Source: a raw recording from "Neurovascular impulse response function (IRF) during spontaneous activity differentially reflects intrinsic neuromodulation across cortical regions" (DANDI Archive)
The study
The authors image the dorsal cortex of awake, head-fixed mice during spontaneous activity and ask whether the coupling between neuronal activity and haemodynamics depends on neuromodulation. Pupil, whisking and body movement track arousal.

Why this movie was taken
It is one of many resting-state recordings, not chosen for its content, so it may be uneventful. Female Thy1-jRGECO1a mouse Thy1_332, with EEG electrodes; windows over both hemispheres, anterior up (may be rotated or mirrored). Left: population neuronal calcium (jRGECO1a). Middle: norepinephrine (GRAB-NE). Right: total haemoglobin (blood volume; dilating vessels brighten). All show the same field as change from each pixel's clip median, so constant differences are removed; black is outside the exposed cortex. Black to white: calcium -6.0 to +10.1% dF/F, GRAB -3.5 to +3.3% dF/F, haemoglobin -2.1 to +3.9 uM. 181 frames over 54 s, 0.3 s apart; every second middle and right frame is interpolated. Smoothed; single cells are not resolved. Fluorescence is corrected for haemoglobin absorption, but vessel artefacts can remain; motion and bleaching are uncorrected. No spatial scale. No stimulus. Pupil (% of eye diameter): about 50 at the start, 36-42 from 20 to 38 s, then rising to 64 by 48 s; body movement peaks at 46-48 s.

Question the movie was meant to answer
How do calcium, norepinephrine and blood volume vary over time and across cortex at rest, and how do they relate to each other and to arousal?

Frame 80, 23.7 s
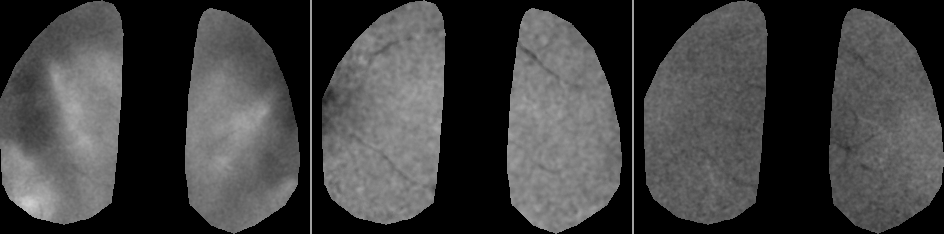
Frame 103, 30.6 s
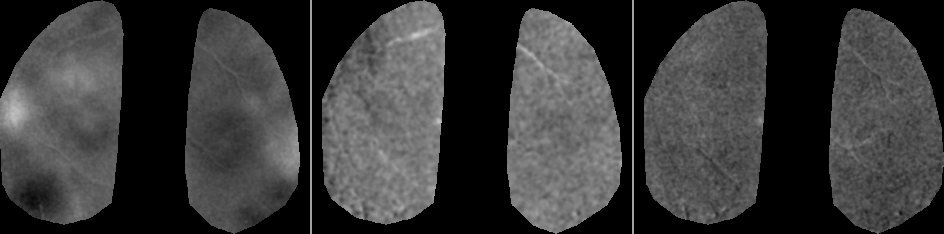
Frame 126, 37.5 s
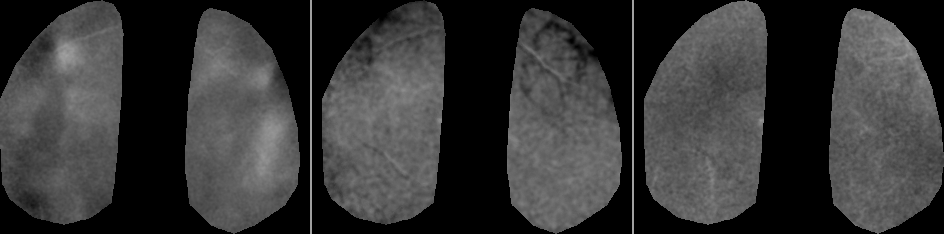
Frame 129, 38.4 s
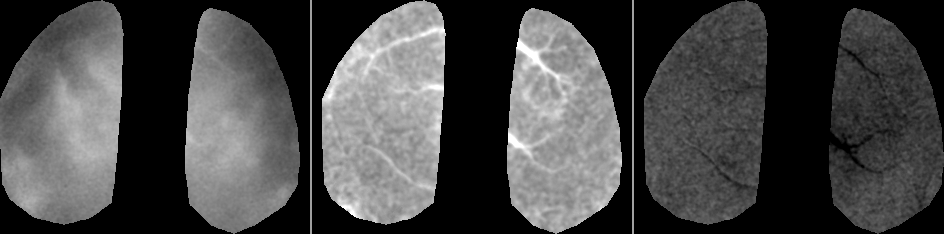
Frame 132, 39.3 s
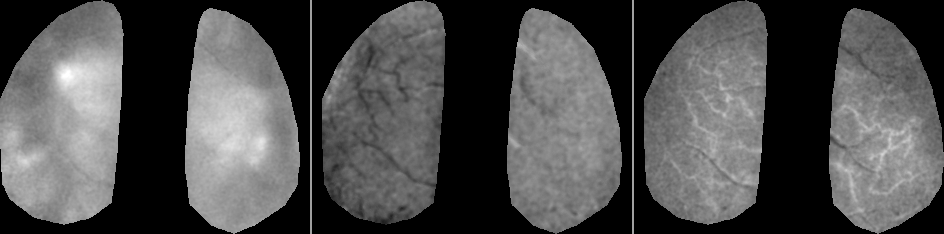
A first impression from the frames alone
Similar medial calcium bouts fill arteries sharply once the pupil is widening, but give only a diffuse blood-volume rise when it is small. Seen: at 23.1-23.7 s and 29.1 s medial-central cortex of both hemispheres is active in nearly the same shape as at 38.4 s. After the earlier bouts blood volume rises diffusely (24.6 s) or weakly, without outlined arteries. After the 38.4-38.7 s bout, and again at 43.2 s, winding arteries fill along their whole length in both hemispheres. Inference: arterial gain may change with arousal, for example through lower resting tone, cholinergic or noradrenergic modulation, or larger spiking per unit calcium. Against it: the 38.7 s peak was stronger (above the display range), and a unilateral arterial lace at 18.3-18.6 s occurred with the pupil near 40%, so a threshold or integrated-activity rule could also explain it. This bears directly on the study's question.

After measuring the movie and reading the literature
Bigger calcium bursts fill cortical arteries more visibly
In one resting mouse, surface arteries stood out in the blood-volume map after later bursts of activity that were several times larger than the earlier ones, so this clip does not need a change in arterial gain, although two other recordings show more filling at arousal onset than quiet-period calcium predicts.

Which tests does the claim need? Bouts matched for calcium size and duration across pupil states do not exist in these clips, so the direct test cannot be run. The first reader's second test, one linear kernel for both states, was run; it passes in this clip and fails or is uninformative in the two other clips with an arousal onset.

A quiet mouse becomes aroused from about 38 s. Earlier medial calcium bouts left a haze of blood volume; later ones made winding arteries stand out in both hemispheres. The shapes of the bouts are similar, r 0.53-0.85, the sizes are not: in a strictly medial region the 38.7 s bout has roughly two to four times the peak and five to ten times the integrated calcium. Artery filling per peak calcium is mixed, neither consistently higher nor lower.

A kernel trained only before 38.1 s predicts the later artery peak in 2 of 2 hemispheres: 3.0 against 2.7 uM on the left, 3.4 against 2.9 on the right; shuffled calcium predicts about 0.2. This shows that no gain change is needed here. It does not exclude one: intervals span nearly twofold, and the predicted response fades too early.

Nor were arteries silent before. They change 1.2-1.4 times as much as tissue throughout the quiet period, and the right side shows a lace at 18.6 s with the pupil near 40. A third of the later response added to a quiet frame looks faint, so display visibility explains much of the contrast, less well on the left.

Evidence against: in the same mouse's other recording, rec_16137872, the quiet kernel under-predicts the onset in both hemispheres, on the left clearly (2.5 observed, 1.1 predicted, upper bound 2.1). rec_16137902 also under-predicts, with too little quiet data to count. Tissue is under-predicted as well as arteries, so this is not arterial gain. It may be extra arousal drive, a longer kernel, or noise in weak quiet calcium. The artery-to-tissue slope does rise at 38-44 s here in all masks, but with low-pupil masks it rises in 0 of 7 hemispheres of the other movies.

The record's abstract already says that calcium alone fails at high arousal; the paper was not available. Linear coupling and arousal-related arterial dilation are in print. What is seen is larger filling after larger bouts, in one mouse's clip. The cause, and any role of pupil, norepinephrine or acetylcholine, is untested. I judge this mostly ordinary hyperaemia, with the artery-specific claim unsupported.

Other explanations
1. Extra filling at arousal onset beyond calcium (gain, or an additive arousal drive), not specific to arteries: about 0.2. For: rec_16137872 left observed 2.50 vs predicted 1.07 [0.19-2.06] uM, and left tissue 2.01 vs 0.64 [0.03-1.27]; right 2.75 vs 2.06 [0.52-4.44] and 2.44 vs 1.20 [0.19-2.63]. Quiet bouts there gave 0.86/1.06 uM for integrated calcium 7.8/5.1, against 2.84/3.61 for 12.9/10.1 in main. An additive pupil term raises CV R2 in rec_16137902 (0.51/0.27 to 0.74/0.64) and rec_16137872 right (0.78 to 0.83), and lowers it in main. Against: main. Alternatives: regression dilution from weak quiet-period calcium, a 4.2 s kernel too short for a sustained bout.
2. Arterial gain specific to widening pupil (first reader): about 0.1. For: artery/tissue slope rises at 38-44 s in main in 8 of 8 mask-by-hemisphere cases; L 1.33-1.56, R 1.22-1.40 with the circular 45-48 s mask, 1.40-1.48 and 1.40-1.57 with the low-pupil mask, most intervals overlapping or nearly so; all-frame masks also rise in rec_16137872, 1.28-1.74 and 1.18-1.58. Against: low-pupil masks rise in 0 of 7 other hemispheres; in rec_16137872 tissue is under-predicted at least as much as artery.
3. Threshold/expansive nonlinearity: about 0.05; squared terms lower CV R2 in main and rec_16137872, raise it in rec_16137902 left and right, rec_16137895 left and rec_16137850.
4. Motion or haemoglobin artefact producing the lace: <0.03. Paired bright/dark edges on large vessels at 25.2 and 26.7 s suggest small shifts, but the winding bilateral lace is not such pairs. GRAB darkening along vessels mirrors Hb, so GRAB was not used as NE there.

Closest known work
Nearest: PMC10592480 (passages opened): widefield calcium and HbT in awake mice; neural events followed by HbT rises, mathematically consistent with a linear convolution. Same: linear account across behaviour. Differs: no artery/tissue split or pupil test. Left as new: nothing established here.
PMC7556878 (passages opened): locomotion drives robust arterial dilation with gamma power and neuronal calcium; also shows large differences in arterial diameter for similar neural activity under nNOS manipulation. Differs: two-photon, drugs/chemogenetics.
PMC4922613 (passages opened): global haemodynamic fluctuations correlate with pupil. Differs: visual cortex, no calcium.
PMC7758068 (passages opened): arousal state strongly modulates HbT and arterioles, largest in sleep. Differs: sleep states.
PMC11177117 (passages opened): imaging method with jRGECO1a and GRAB-ACh. PMC5206542: not available.

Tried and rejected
Circular artery masks (45-48 s) replaced by low-pupil and 18.6 s masks. High-variance ROI replaced by a strictly medial ROI, because the left high-variance ROI held lateral patches; same outcome. Automatic event list (output cut off): gain -0.37 to 2.37, dominated by ongoing Hb oscillation, not used. Calcium-to-Hb fit is weak in rec_16137895 and rec_16137850 (blocked CV R2 -0.01 to 0.25), so they cannot test gain. Cross-movie kernels in the same mouse: r 0.82-0.91, slopes 1.3 and 0.71-0.77, so main responds about 30% more per calcium than rec_16137872 overall.
Could processing have produced it? Partly. Clip-median subtraction, one fixed grey scale and smoothing make small artery signals look diffuse. Interpolation leaves 0.6 s Hb sampling and can miss a short peak. Eight-bit clipping: 23% of left calcium pixels at 38.7 s, 10% of right artery pixels at 39.6 s, up to about 80% of right artery pixels near 46.5 s (plot), so predictions for 45-50 s are not a clean test. Excerpting: 54 s gives one isolated onset bout.

